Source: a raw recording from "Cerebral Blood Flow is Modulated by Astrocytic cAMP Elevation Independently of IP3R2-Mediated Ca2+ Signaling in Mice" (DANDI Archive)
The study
Astrocytes wrap the brain's blood vessels. The authors ask whether raising cAMP in mouse cortical astrocytes changes vessel diameter, and whether calcium release through IP3R2 is needed. They use bPAC, an enzyme that makes cAMP under blue light, delivered to astrocytes by AAV.

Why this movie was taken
It is one of many recordings, from the control group compared with bPAC mice, and was not chosen for what it shows. Female, 12 weeks, ketamine-xylazine anaesthesia; the file metadata lists an Itpr2 (IP3R2) mutant strain, so the IP3R2 genotype is uncertain. Somatosensory cortex from above, one-photon macroscope. Left: albumin-mScarlet in plasma, vessels bright. Right: smoothed change from the first 18 s, -5% (black) to +5% (white), mid-grey none. Bright lines along both walls mean widening, dark lines narrowing, one of each movement. Blue light is on from 18.9 to 19.9 s; its leak can dim all vessels. The clip runs 0 to 119.2 s, 150 frames 0.8 s apart, each averaging 4 raw frames; it is an excerpt. Sideways shifts were corrected and broad brightness changes divided out. Slow, even brightening can come from background bleaching. Scale unknown.

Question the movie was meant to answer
Does vessel diameter change after a blue-light pulse in a control mouse, and if so where and when?

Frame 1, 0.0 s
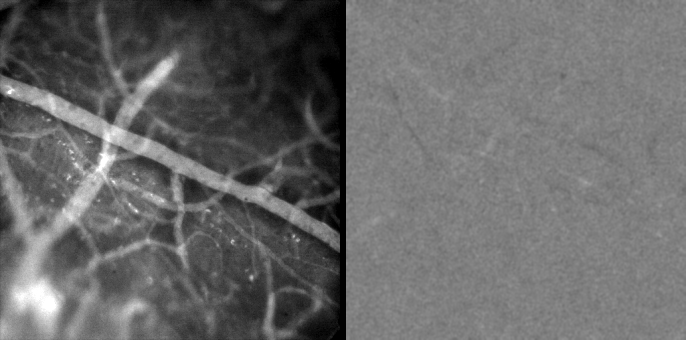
Surface vessels of the somatosensory cortex carry blood over and into the tissue, and albumin-mScarlet in the plasma marks their lumens. A long, even-calibre vessel crosses another of similar width that broadens toward a confluence. The first is probably a pial artery and the second a vein, though one frame cannot prove it. Finer branches form a network around them. Bright specks near some vessels may be perivascular macrophages that have taken up albumin.

Arterial diameter is set by smooth muscle, whose contraction depends on calcium and is opposed by cAMP and nitric oxide. Astrocyte endfeet, unlabelled here, wrap vessels within the cortex and can release vasoactive signals. In bPAC mice, blue light would raise astrocytic cAMP. This control animal tests what the pulse does without that drive, which matters because strong blue light alone has lowered smooth-muscle calcium, dilated surface arterioles and raised cortical blood flow in naive mice (PMC5290324). Ketamine-xylazine also alters resting tone, and the uncertain IP3R2 genotype limits any inference about astrocyte calcium.

Before the pulse, the vessels are near their baseline calibre: the change map is almost uniformly grey, with no paired lines along the large vessels' walls. A faint dark line over one fine branch suggests slightly less plasma signal than its baseline average, possibly spontaneous fluctuation in calibre or red-cell content, or slight residual motion.

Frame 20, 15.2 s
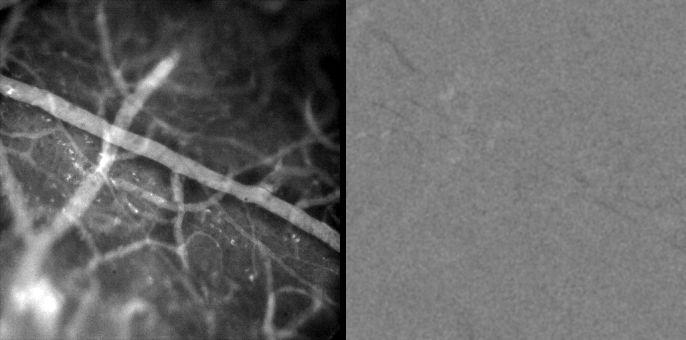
Before any blue light, the small vessels already pass parcels of altered blood along a fixed route. At a small junction beside the probable vein, the plasma signal drops at 1.6 to 2.4 s. The darkening then moves out along an outlying branch and down a narrow stem beside the vein, rounds a bend by 3.2 s and lies across the probable artery's course by 4.0 s. Brighter plasma follows, and a second dark parcel passes from 8.0 to about 10.4 s. Movement in this order fits streams rich in red cells, and so poor in labelled plasma, better than local constriction.

The long, even vessel changes calibre. It widens by about 1% along its whole length at 0.8 to 2.4 s, with faint bright lines on both walls, then narrows by about 1% at 5.6 to 8.0 s and returns to baseline. The other large vessel does not follow. Only the even vessel swings, along its whole length, which fits vasomotion by smooth muscle and supports calling it an artery, though pulse sampling could contribute. By 15.2 s neither shows a sustained change. A response to the pulse must exceed or outlast these fluctuations.

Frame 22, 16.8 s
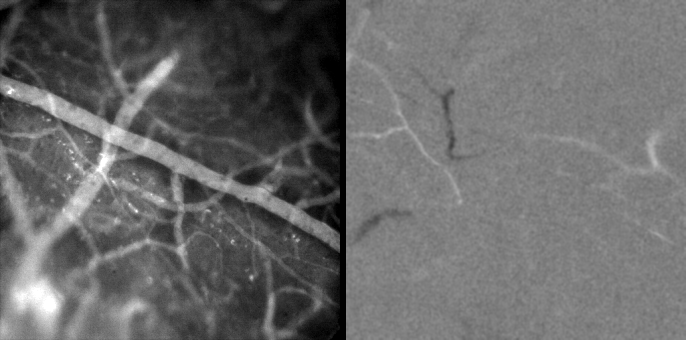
The microcirculation is again redistributing its contents, about 2 s before the blue light, so the pulse cannot be the cause. A separate fine branch that crosses both large vessels, together with its side branch, brightens faintly at 16.0 s and strongly by 16.8 s, as does a small network on the other side of the probable artery. The stem beside the probable vein darkens instead: first at its junction at 16.0 s, then along its length and into the outlying branch by 16.8 s. This is the order of the earlier passages, so another stream rich in red cells, and so poor in labelled plasma, is probably moving along it. Opposite changes in neighbouring vessels argue against a light change and fit uneven red-cell distribution at branch points; local calibre changes remain possible.

Neither large vessel shows clear paired wall lines, so neither has clearly changed diameter.

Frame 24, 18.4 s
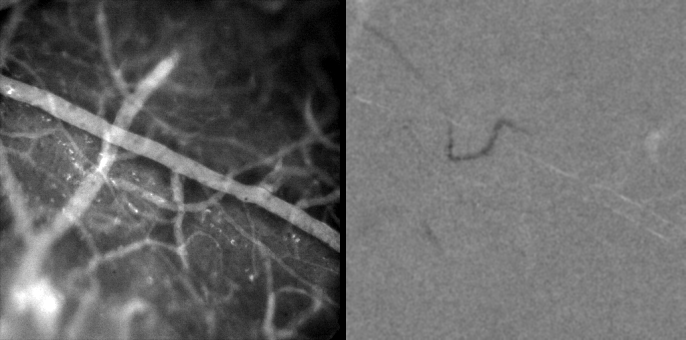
The microcirculation passes a parcel of altered blood along one small vessel, still before the blue light. The darkening that occupied the stem beside the probable vein at 16.8 s extends by 17.6 s round a bend and across the probable artery, toward the network on its other side. By 18.4 s the first part has largely cleared while the later part stays dark. A front and tail advancing in the same order fit a stream rich in red cells, poor in labelled plasma, better than local constriction.

The bright branches return nearly to baseline, confirming brief fluctuations.

The probable artery widens by about 1% from 17.6 s, along most of its length, with faint paired bright lines on parts of its walls. This matches its widening at about 1 to 2 s. Because it begins before the pulse, it probably reflects spontaneous vasomotion, and any later widening must be judged against it. The vein shows no clear diameter change.

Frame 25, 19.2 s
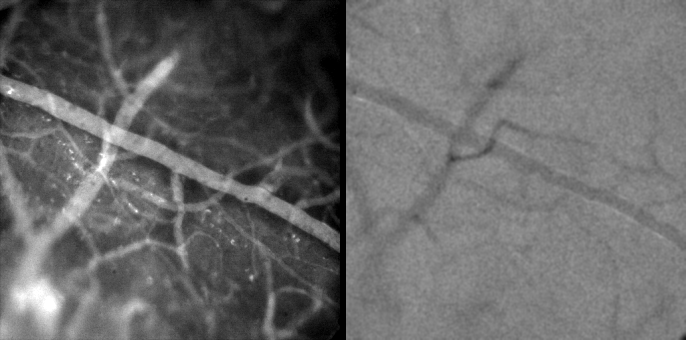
No vessel shows a diameter response to the blue light yet. The probable artery, the probable vein and many finer branches dim together across their full widths in one 0.8 s step, as light leak would produce. Simultaneous constriction should instead darken the walls, and plasma would be unlikely to lose label everywhere at once. Smooth muscle has also had only a fraction of a second to respond, whereas light-evoked dilation in other work develops over seconds.

The probable artery keeps faint bright lines along stretches of its walls, seen beside the dimmed lumen. They continue the slight widening that began before the pulse, so they cannot be credited to it; the dimming makes their strength hard to compare. The vein shows no paired wall lines.

The small crossing vessel still carries its parcel of altered blood: its earlier stretch beside the vein has largely cleared, while darkening reaches farther beyond the artery. This continued advance supports a passing stream rich in red cells, although leak may exaggerate its leading end.

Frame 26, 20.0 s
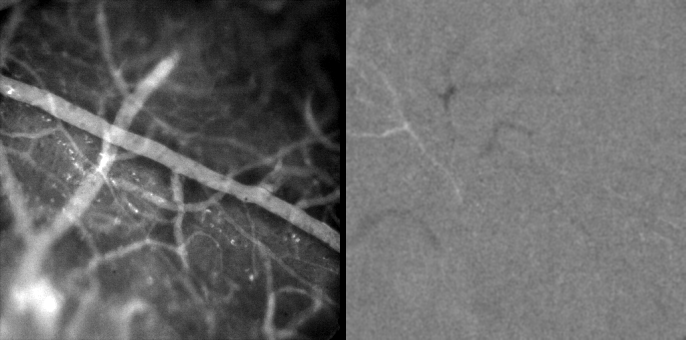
The large vessels show no diameter response just after the blue light ends. The probable artery, the probable vein and the other dimmed branches recover across their full widths within one 0.8 s step. That matches light leak switching off and is too fast and uniform for smooth muscle relaxing. The probable artery's slight pre-pulse widening is subsiding, to about half of its 1% peak, and its faint paired wall lines have nearly gone. It is still too early to exclude a slower dilation.

The small vessels keep redistributing their contents. The darkening in the small crossing vessel has cleared beside the vein and remains only faintly at and beyond the artery, as expected if the tail of a red-cell-rich stream has moved on. The branch that fluctuated before the pulse brightens again with its side branch, while the small junction near the vein darkens. Similar, opposite-signed changes preceded the light, so these probably reflect shifting plasma and red-cell content, though local calibre changes remain possible.

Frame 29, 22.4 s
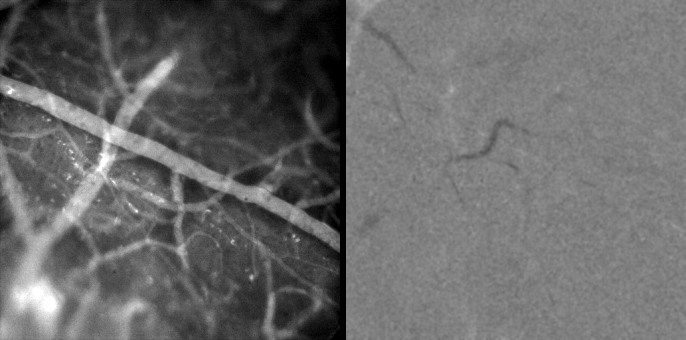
The large vessels still show no diameter response 2.5 s after the blue light: neither the probable artery nor the probable vein has paired bright wall lines, and the artery has fallen slightly below its baseline calibre. A slower dilation remains possible.

The microcirculation instead splits a parcel of altered blood at a branch point. By 20.8 s darkening spreads from the small junction near the vein into two limbs. By 22.4 s the junction has cleared, with one parcel travelling away along the outlying branch and the other rounding the bend and crossing the probable artery. Fronts and tails moving outward together fit a red-cell-rich stream better than local constriction. The junction therefore sends blood into both limbs, but that alone does not make them arterioles: the outlying branch ends at a larger vessel that the fluctuating branch also meets, so it could be a capillary or venular link. The second parcel repeats the pre-pulse route at roughly the same pace, so the light need not have caused it.

The previously bright branch loses its excess plasma signal, first beyond its side-branch junction, then along both other limbs, and is slightly dark in places by 22.4 s, consistent with another passing parcel.

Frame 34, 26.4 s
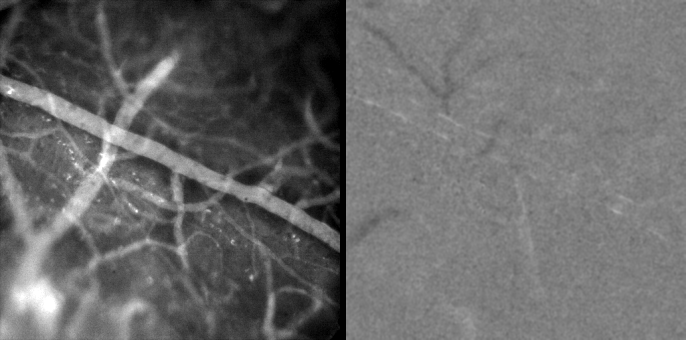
The probable artery swings from slight narrowing to slight widening. It is about 0.7% below baseline at 23.2 to 24.0 s and about 0.7% above it at 25.6 to 26.4 s, when bright lines appear on opposite walls near the vein crossing. The swing runs along most of its length. At about 6 s after the light, this timing could fit a slow light-evoked dilation. However, the widening is no larger than those before the pulse and is preceded by narrowing, so spontaneous vasomotion remains at least equally plausible unless it grows or lasts. The vein shows no paired wall change.

The small vessels deliver another parcel of altered blood. It is faint at the junction and in a wider limb leading away from it at 24.0 s, and stronger at the junction near the vein by 24.8 s. It then advances both outward along the outlying branch and down the stem toward the artery-crossing bend, while the stem clears behind it. This repeated, ordered splitting strengthens the reading of red-cell-rich flow through branching vessels, rather than local constriction.

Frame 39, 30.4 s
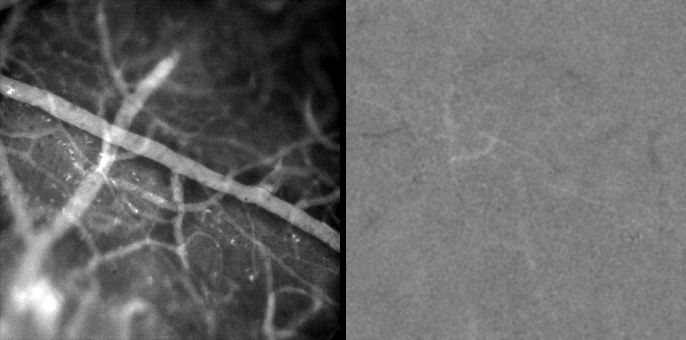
The probable artery stays slightly wide and then begins to relax. From 27.2 to 28.8 s its calibre is about 1% above baseline along most of its length, with bright lines on both walls and no matching dark lines opposite, so sideways motion is an unlikely cause. The wall lines fade from 29.6 s and about half of the widening remains at 30.4 s. This episode, about 6 to 11 s after the light, lasts somewhat longer than the widenings before the pulse but is no larger and no more extensive. A small delayed effect of blue light on smooth muscle is therefore possible, but it cannot be separated from vasomotion. The vein shows no paired wall change.

The red-cell-rich parcel clears from the junction's limbs, and the same route then brightens: first the stem beside the vein and its bend at 28.8 s, then across toward the artery by 30.4 s. A plasma-rich stream probably follows. The fluctuating branch darkens at 29.6 s and clears by 30.4 s as its side branch darkens, consistent with another parcel moving on.

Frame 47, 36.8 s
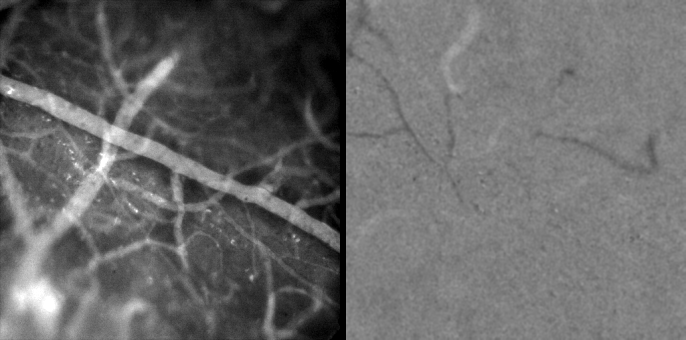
The probable artery has lost its slight widening: it is within about 0.4% of its baseline calibre from 31.2 s and at baseline at 36.8 s, about 17 s after the light. The vein shows no paired wall change either. The earlier episode was therefore brief, which favours vasomotion over a sustained light response.

The microcirculation keeps sorting plasma and red cells. A plasma-rich stream crosses the artery by 31.2 s. Darkening then gathers at the junction by 34.4 s, moves out along the outlying branch and reaches the stem's lower end and bend by 36.0 s, consistent with a following red-cell-rich parcel. Brightening at the junction at 36.0 s spreads by 36.8 s along the wider limb that leads away from it, while the stem stays dark. Daughter vessels thus carry opposite contents, as expected from uneven division at a fork.

The fluctuating branch is dark at 31.2 to 32.8 s, clears by 34.4 s, then darkens again with its side branch. A fine vessel across the artery darkens over a long stretch in the last 0.8 s, at the same moment as this branch. Simultaneous change in separate vessels suggests a shared shift in supply, but is too abruptly sampled to exclude local narrowing.

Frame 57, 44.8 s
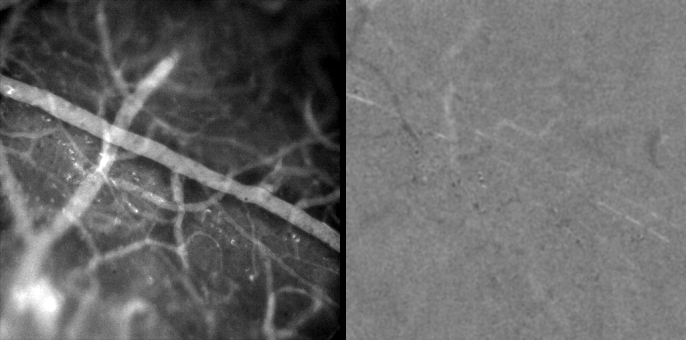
The stem beside the vein slows down sharply. Its parcels had covered about four artery widths per second, but between about 41.6 and 45.6 s a short dark parcel creeps from the lower stem round the bend at less than one artery width per second. A plasma-rich stretch ahead of it, at the bend by 40.8 s, takes until 44.8 s to reach beyond the artery. Bright plasma follows behind. Contents that keep their order while slowing fit a fall in the pressure driving this link; local constriction upstream could contribute.

The probable artery narrows to about 0.9% below baseline at 41.6 s, then widens to about 1% above it by 44.8 s, about 25 s after the light. Bright lines appear in separate stretches on both walls, yet most of the length widens together, and no dark lines suggest a sideways shift. This narrow-then-wide swing, as large as earlier ones, favours slow vasomotion over one light-evoked dilation. The vein shows no paired wall change.

The fluctuating branch clears at 38.4 s and darkens again at 40.0 s and by 44.0 s. The long dark vessel across the artery largely clears by 38.4 s except for a short limb.

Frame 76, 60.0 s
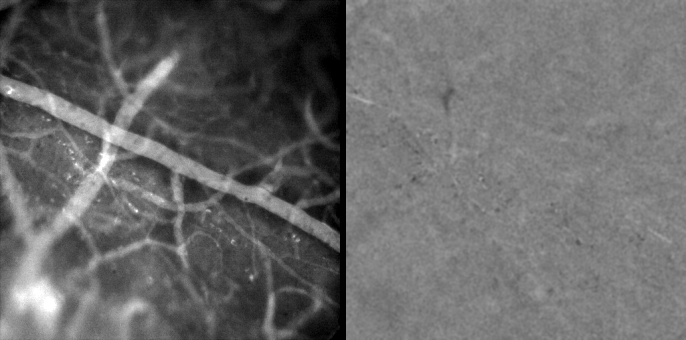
Flow in the stem nearly stops. From 56.0 to 58.4 s a row of dark and bright beads stands still in the stem and bend, then clears by 59.2 s and gives way to a new dark parcel at the junction at 60.0 s. A pause of about 2.4 s resembles the transient stalls seen in cortical capillaries in other work (PMC12340613). During it the wider limb leaving the junction is bright, while the fluctuating branch, its side branch and the fine vessel across the artery are dark, so supply is probably shifting between pathways. The same combination was present at 36.8 and 47.2 s, but also near 40.0 and 44.0 s, so it recurs irregularly. In between, normal passage resumes: a dark parcel fills the junction and stem at 49.6 s and has crossed the artery by 52.0 s, with bright plasma at the bend behind it.

The probable artery widens again by about 1% at 48.8 s, 52.8 to 54.4 s and 59.2 s, on both walls, with returns to baseline near 51 and 57 s. Repeated swings of this size further favour vasomotion over a light response. The vein shows no paired wall change.

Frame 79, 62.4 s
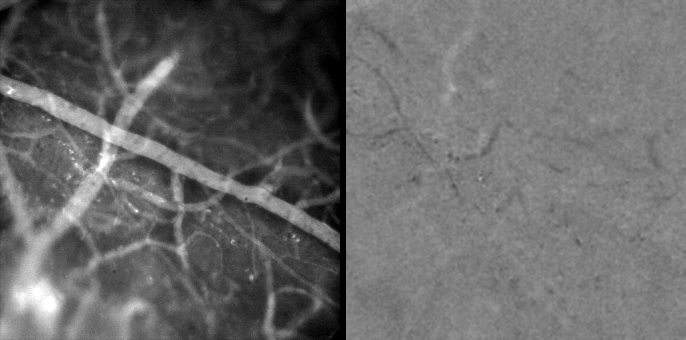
The junction again divides a red-cell-rich parcel between two of its branches. From the junction at 60.0 s, darkening fills the stem to its bend by 60.8 s, then rounds the bend toward the probable artery by 61.6 s as the stem clears from its upstream end. A fainter parcel moves outward along the outlying branch over 60.8 to 62.4 s. By 62.4 s the wider limb and the junction brighten, so plasma-rich blood probably follows. The parcel in the stem hardly advances between 61.6 and 62.4 s, as if flow there were slowing again. Its earlier ordered passage favours moving blood over local constriction.

The fluctuating branch, its side branch and several fine vessels across the artery darken strongly by 62.4 s. With the bright wider limb, this repeats the combination seen at 57.6 s, which supports a shared shift in supply, but only about 5 s later, so no fixed period is established.

The probable artery falls from its widening at 59.2 s to slightly below baseline at 61.6 s and is near baseline at 62.4 s, so its last widening was not lasting. The vein shows no paired wall change.

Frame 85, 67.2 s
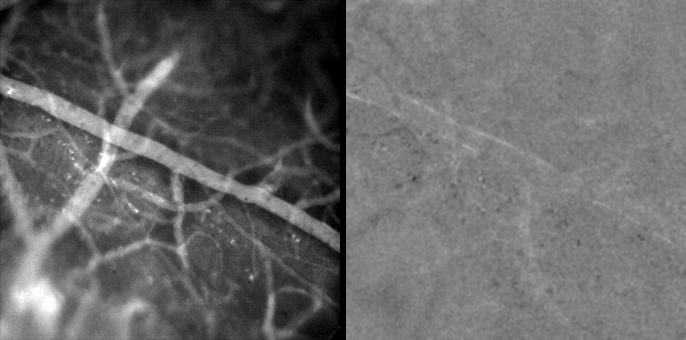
The probable artery begins another spontaneous-looking widening, about 47 s after the light. A wall line returns at one end by 64.8 s, and by 67.2 s the artery is about 1.5% wider, the largest change so far, with bright lines on both walls and every measured stretch widened. No opposing dark lines suggest sideways motion. The late start, after the artery had been at baseline, favours smooth-muscle vasomotion over a delayed light response; its sharp strengthening in the last 0.8 s could include pulse sampling. A side vessel meeting the artery brightens across its width, probably from more plasma or slight widening. The vein shows no paired wall change.

The junction divides another red-cell-rich parcel. The previous one lingers in the bend and crossing until about 64.0 s. Plasma-rich blood reaches the bend by 64.8 s as the junction darkens; darkness then enters the stem at 65.6 s and rounds the bend at 66.4 s, while a fainter parcel moves out along the outlying branch. The fluctuating branch also clears and darkens again by 66.4 s. Such short, uneven intervals give these parcels no fixed period.

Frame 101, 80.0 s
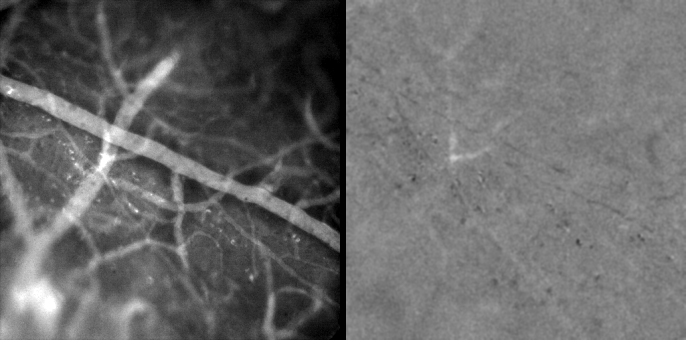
The probable artery holds its widening for about ten seconds, then lets go and narrows. Its calibre stays about 1% above baseline from 67.2 to 76.0 s, even where the wall lines look faint or one-sided, and then falls to about 1% below baseline at 80.0 s, a minute after the light, with dark traces along its far part. This is its longest widening so far. It began 47 s after the pulse and ended in narrowing, so slow smooth-muscle vasomotion explains it better than a maintained light response. The vein shows no paired wall change.

The stem now carries mostly plasma-rich blood. Brightness holds at its bend from 68.0 s and reaches across the artery by 73.6 s. A beaded bright stretch fills the stem at 77.6 s, and by 80.0 s is strongest at the bend and beyond, probably plasma broken up by small red-cell groups. The brightness hardly shifts between frames, so it does not reveal how fast the stream moves, and dark parcels could have passed between observations. The fluctuating branch darkens with its side branch at 77.6 s, then partly clears.

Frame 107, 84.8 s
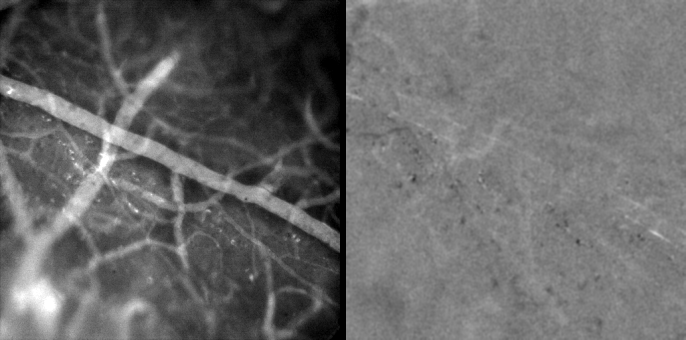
The probable artery again moves from slight narrowing to slight widening, about a minute after the light. The faint dark traces along its far part persist at 80.8 s and are largely gone by 82.4 s. Bright wall lines then appear at 83.2 s, near both ends, and by 84.8 s they lie on both walls in broken stretches with no opposing dark lines; the average calibre has risen by nearly 2% from its low at 80.0 s. This repeated narrow-then-wide cycling in the same vessel, so late, fits smooth-muscle vasomotion better than a response to the pulse. The vein shows no paired wall change.

The stem keeps delivering plasma-rich blood until its supply changes. Brightness occupies the stem and the wider limb that leaves the same junction by 81.6 to 83.2 s and strengthens across the artery at 84.0 s. By 84.8 s the stem has faded while the downstream crossing stretch stays faintly bright, as if the tail of the stream were passing. The fluctuating branch darkens with its side branch from 80.8 s, most clearly at 83.2 s; its far end has cleared by 84.8 s while the side branch remains dark, consistent with another red-cell-rich parcel.

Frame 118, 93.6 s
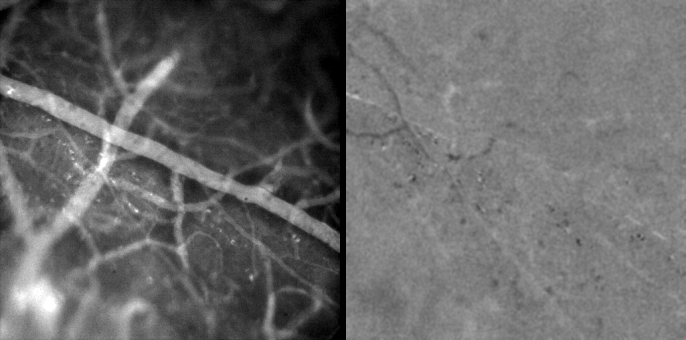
The junction divides another red-cell-rich parcel after several seconds of plasma-rich supply. Plasma fills the stem, bend and artery-crossing stretch by 88.0 s and is fading by 90.4 s. Darkening then occupies the junction and upper stem at 92.0 s. By 93.6 s the junction is bright again, while darkness has reached the bend and the crossing stretch, and a fainter dark stretch lies farther out along the outlying branch. A trailing edge that clears to brighter than baseline fits plasma following moving red cells, not local constriction. The fluctuating branch, weakly dark at 88.0 to 89.6 s, clears by 92.0 s and then darkens strongly with its side branch within 1.6 s.

The probable artery loses its slight widening by 88.0 s, then widens again by about 0.8 to 1% from 91.2 to 93.6 s. The bright line is plainest on one wall near one end, but most of the length is slightly wider. More than 70 s after the light, this matches its earlier vasomotion. The vein shows no paired wall change.

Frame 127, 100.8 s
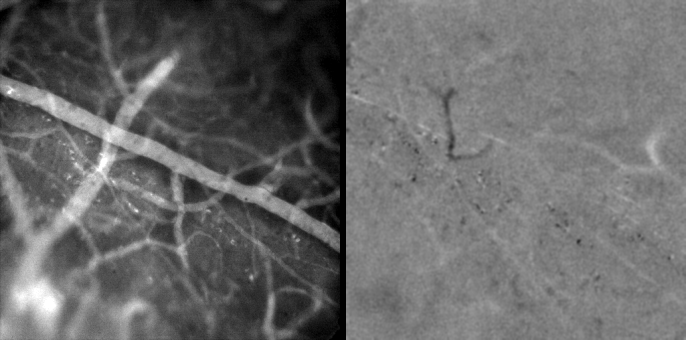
The junction beside the probable vein receives a strong new red-cell-rich parcel after a spell of plasma-rich supply. The previous parcel has mostly left the bend by 94.4 s, and plasma brightens the stem behind it, most clearly at 98.4 to 99.2 s. A limb reaching the junction from across the vein then darkens at 99.2 to 100.0 s, and the junction and upper stem with it by 100.0 s. By 100.8 s darkness fills the junction, stem and bend while that limb has cleared. The front therefore moved in through this limb, which makes it a likely feeder, and local narrowing is less likely. The fluctuating branch clears by 96.0 s, darkens again with its side branch by 98.4 s, then clears as the stem darkens. Across the artery, a curved vessel and its long connecting branch brighten by 100.8 s, probably with plasma, so supply still varies separately between neighbouring vessels.

The probable artery stays slightly wide to 96.0 s, dips to just below baseline at 98.4 s and is about 0.8% wider again at 100.8 s, along its whole length. This is another vasomotion-like swing about 81 s after the light. The vein shows no paired wall change.

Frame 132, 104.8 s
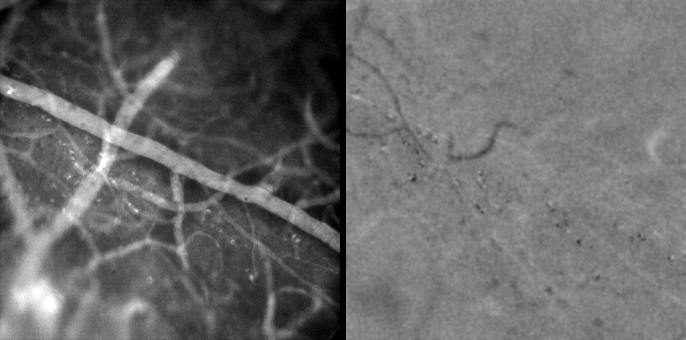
The junction divides two red-cell-rich parcels in quick succession. The darkness that filled the stem at 100.8 s rounds the bend and crosses the probable artery by 101.6 s, an ordered advance that fits moving blood rather than local narrowing. As the stem starts to clear, a second parcel darkens the junction and stem at 103.2 s, is strongest at the bend by 104.0 s, and occupies the crossing stretch by 104.8 s with the stem nearly clear behind it. Fainter darkness moves out along the outlying branch, reaching its far part as the junction clears.

The fluctuating branch darkens with its side branch from 103.2 s, strongly by 104.8 s. Across the artery, the curved vessel stays bright while its connecting branch fades, returns and fades again, so its plasma content probably varies.

The probable artery remains slightly wide, by about 0.5 to 0.9%, although its visible wall line is weak and mainly on one wall near one end. This lies within the range of its earlier swings, so 85 s after the light it does not indicate a response to the pulse. The vein shows no paired wall change.

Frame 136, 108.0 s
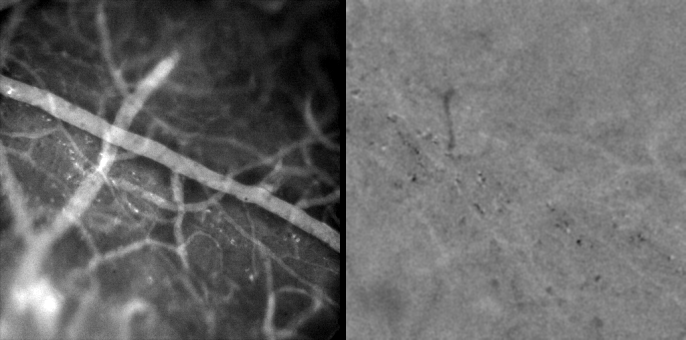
The junction passes red-cell-rich parcels in close succession, now spaced by only about 2 to 3 s. The parcel occupying the artery-crossing stretch at 104.8 s clears from the bend first and lingers at its downstream end at 105.6 s, while the limb from across the vein carries fresh darkness toward the junction. A weaker parcel lies in the stem at 106.4 s and reaches the bend and start of the crossing stretch by 107.2 s. By 108.0 s a stronger one fills the junction and stem. Such rapid refilling and clearing fits moving blood better than repeated constriction.

The fluctuating branch and its side branch stay dark through 106.4 s, fade by 107.2 s and are clear at 108.0 s. Across the artery, the curved vessel loses much of its brightness after 104.8 s, then brightens faintly with its connecting branches by 108.0 s, probably as plasma content rises again.

The probable artery is about 1% wider at 106.4 s and falls to about 0.3% above baseline by 108.0 s, 88 s after the light, so this widening did not last. The vein shows no paired wall change.

